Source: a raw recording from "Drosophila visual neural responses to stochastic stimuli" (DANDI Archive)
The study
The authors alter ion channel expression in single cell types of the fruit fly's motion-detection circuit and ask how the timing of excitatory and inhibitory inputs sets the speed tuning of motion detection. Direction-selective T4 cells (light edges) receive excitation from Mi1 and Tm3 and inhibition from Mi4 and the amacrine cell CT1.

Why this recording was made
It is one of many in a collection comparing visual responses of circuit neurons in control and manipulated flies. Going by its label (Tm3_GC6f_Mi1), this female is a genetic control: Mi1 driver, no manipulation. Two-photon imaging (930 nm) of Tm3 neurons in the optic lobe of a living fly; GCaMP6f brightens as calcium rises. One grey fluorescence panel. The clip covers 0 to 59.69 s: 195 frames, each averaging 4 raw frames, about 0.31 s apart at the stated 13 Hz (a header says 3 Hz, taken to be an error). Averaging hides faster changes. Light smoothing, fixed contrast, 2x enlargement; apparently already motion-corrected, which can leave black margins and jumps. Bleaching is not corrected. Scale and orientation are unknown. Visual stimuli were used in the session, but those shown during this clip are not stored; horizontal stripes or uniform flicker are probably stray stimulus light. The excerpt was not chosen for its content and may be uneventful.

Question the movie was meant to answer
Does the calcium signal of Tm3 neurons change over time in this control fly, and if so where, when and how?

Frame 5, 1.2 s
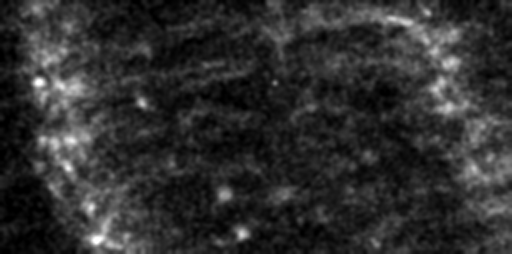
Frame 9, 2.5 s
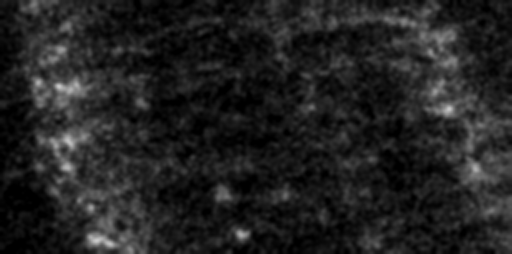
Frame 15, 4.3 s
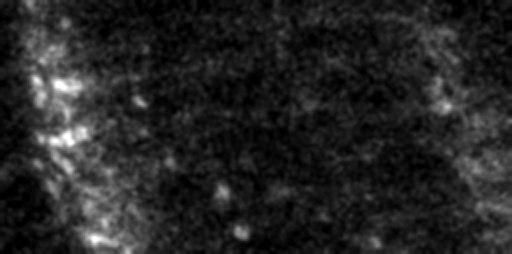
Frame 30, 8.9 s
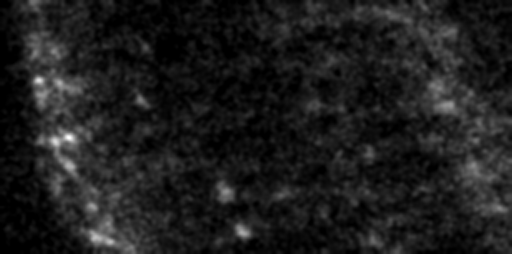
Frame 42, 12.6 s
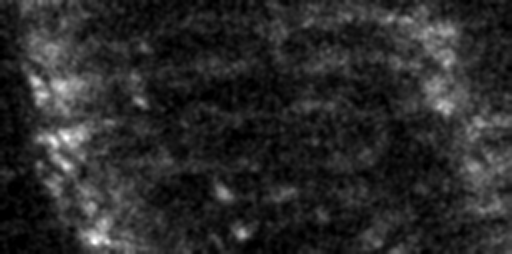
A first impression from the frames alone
Each cycle has two events: a joint onset in both layers, then a bar-layer surge roughly 3.5-5 s later. Frames: joint onsets near 0.9, 10.8, 20.3, 30, 40 (weak) and 50.5 s are followed by bar-layer peaks near 4.6, 14.2, 24.6, 34.2, 44.9 and 55.1 s. The second event therefore falls a little before mid-cycle. Inference: if the cycle were two equal light phases, the first event could be a light-onset response. The second could be a delayed, rebound or opposite-phase response confined to some Tm3 compartments, which a pure ON relay would not be expected to show. With unknown stimulus phase, slow build-up within one phase or a plane change locked to the cycle are equally open.

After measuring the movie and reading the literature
One layer fires alone late in alternate cycles
In one control fly, one of two layers of labelled visual neurons brightened alone late in three of six 10-second cycles (every second one), while in four other flies the layers almost always rose together; the cause is not known.

The decisive tests are missing: stimulus log, volume, single-cell labels and a calcium-insensitive channel are all unavailable. What follows is a measured layer difference with an untested cause, in one fly.

Tm3 neurons arborise in several medulla layers, so layers of the same cells would be expected to brighten together. In four other flies they do, with layer correlations of 0.94-0.99 and only one brief one-layer window among 166 with a rise. In the main movie the correlation is 0.71.

In 3 of 6 cycles, at 4.6, 24.6 and 44.9 s, the bar layer rises 37-44% over rest while the opposite layer changes by -7 to +2%. A scan of the clip finds just these three episodes and none of the reverse kind. Nearly all bright left-layer pixels rise and the maps repeat. Left, right and spot regions move together by no more than 1 px.

The first reader's rule, two events in each cycle, fails in the other three cycles. There both layers are raised late, and the first onset is weak in the bars. The pattern fits 20 s better than 10 s in the bar and right layers, but six cycles allow no p below 0.1, and no other fly alternates. A light-off response should not skip every second cycle unless the stimuli differ, and the half-rise seems to come before the end of a presumed 5 s epoch. Four-frame averaging makes that timing coarse.

I favour, weakly, a difference in visual position: an oblique plane and a structured or alternating stimulus. Within single layers of this fly the ends correlate only 0.61-0.65, early weight changes smoothly down the left layer, and the late signal fades along the tracts. Against it, three of four other flies keep at least 0.75 between any two positions, and the right layer lacks the late event over rows 75-200. A second cell type or true compartments within Tm3 therefore remain open. Averaging and smoothing cannot make one layer rise alone; a single tilted plane can.

The source paper could not be read. The nearest result opened is layer-dependent response strength in C2 and C3. What remains as new is a layer-only event in a Tm3 recording, counted three times in one fly. A subcellular imaging paper recalled from memory could not be opened, so novelty is provisional. Aligning this file to its stimulus log is the first step.

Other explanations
1. A second labelled cell type, or layers of different anatomy from those in the other flies. About 0.2. For: layer-confined event; dim movie (display maximum 1172 raw units against 2205-6131); layer identity unknown. Against: much the same bar pixels take part in joint events (r 0.67-0.73). Driver specificity untested.

2. Compartment-specific calcium within the same Tm3 cells. About 0.15. For: right layer flat at most rows, gradual decay along tracts. Against: layers move together in four other flies, and in the B cycles here. Same-cell identity untested.

3. Light-off, delayed or rebound response. About 0.1. For: peak lies near the end of an apparent 5 s epoch. Against: half-rise seems to precede that end, and the event is missing in 3 of 6 cycles and in 4 of 4 other flies. Untested without the log; 0.31 s sampling is coarse.

4. Focus or plane change. Under 0.05. Against: left, right and spots shift together by at most 1 px at the events, pattern match 0.97-0.98 in the left layer. A tilt along depth cannot be excluded from one plane.

5. Stray light or bleaching. Under 0.02: the opposite layer is flat at the same moments.

The remainder is unassigned (for example spontaneous or state-dependent activity).

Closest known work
Nearest opened: PMC13211874 (passages only). C2 and C3 columnar neurons imaged in layers M1, M5, M8 and M9 to full-field flashes, weaker in proximal layers. Same: calcium in one columnar type depends on medulla layer. Left as new: an event present in one layer and absent in the other at the same moment, in a Tm3 recording, in alternate cycles, cause unknown.

PMC8371135 (opened, passages only): Tm9 and CT1 respond to both polarities over space, and it cites CT1 compartmentalisation (Meier and Borst 2019, not opened). Differs: not Tm3, not timing between layers.

PMC5435463 (opened, passages only): Tm3 as a main T4 input; about 15 ms from Mi1, citing Behnia 2014. Nothing on layer-specific activity in the passages read.

PMC7485980 (opened, passages only): serotonin raises calcium in L2 and L1. Not close.

PMC5606228 (lead from memory: subcellular voltage and calcium imaging, 2016) could not be opened. It may be the true closest result and is untested.

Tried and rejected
Drift and focus: small shared shifts. Noise: checkerboard split-half reliability is 0.999 in both main layers; neighbouring blocks share optical and scattered signal, so this overstates it, but pixel noise is unlikely to explain 0.71. Lag between layers: best lag zero. Sensitivity: the same row-band traces show right-layer rises at the joint events. 10 s locking of the bar residual: only modest (circular-shift rank 0.036). A common stimulus clock across movies: failed, absolute phases disagree. A/B alternation in other movies: not found. A first local-registration run stopped on a coding error and was redone another way.

Data handling: averaging 4 raw frames hides faster structure and blurs rise times, so it affects the offset argument. It applies to both layers equally, so it cannot itself make one layer rise alone. Motion correction and smoothing likewise act on the whole frame. A single plane through a tilted tissue can create an apparent layer difference, and this is the leading reading. The 60 s excerpt contains only six cycles, so the 20 s alternation could be a property of the excerpt.

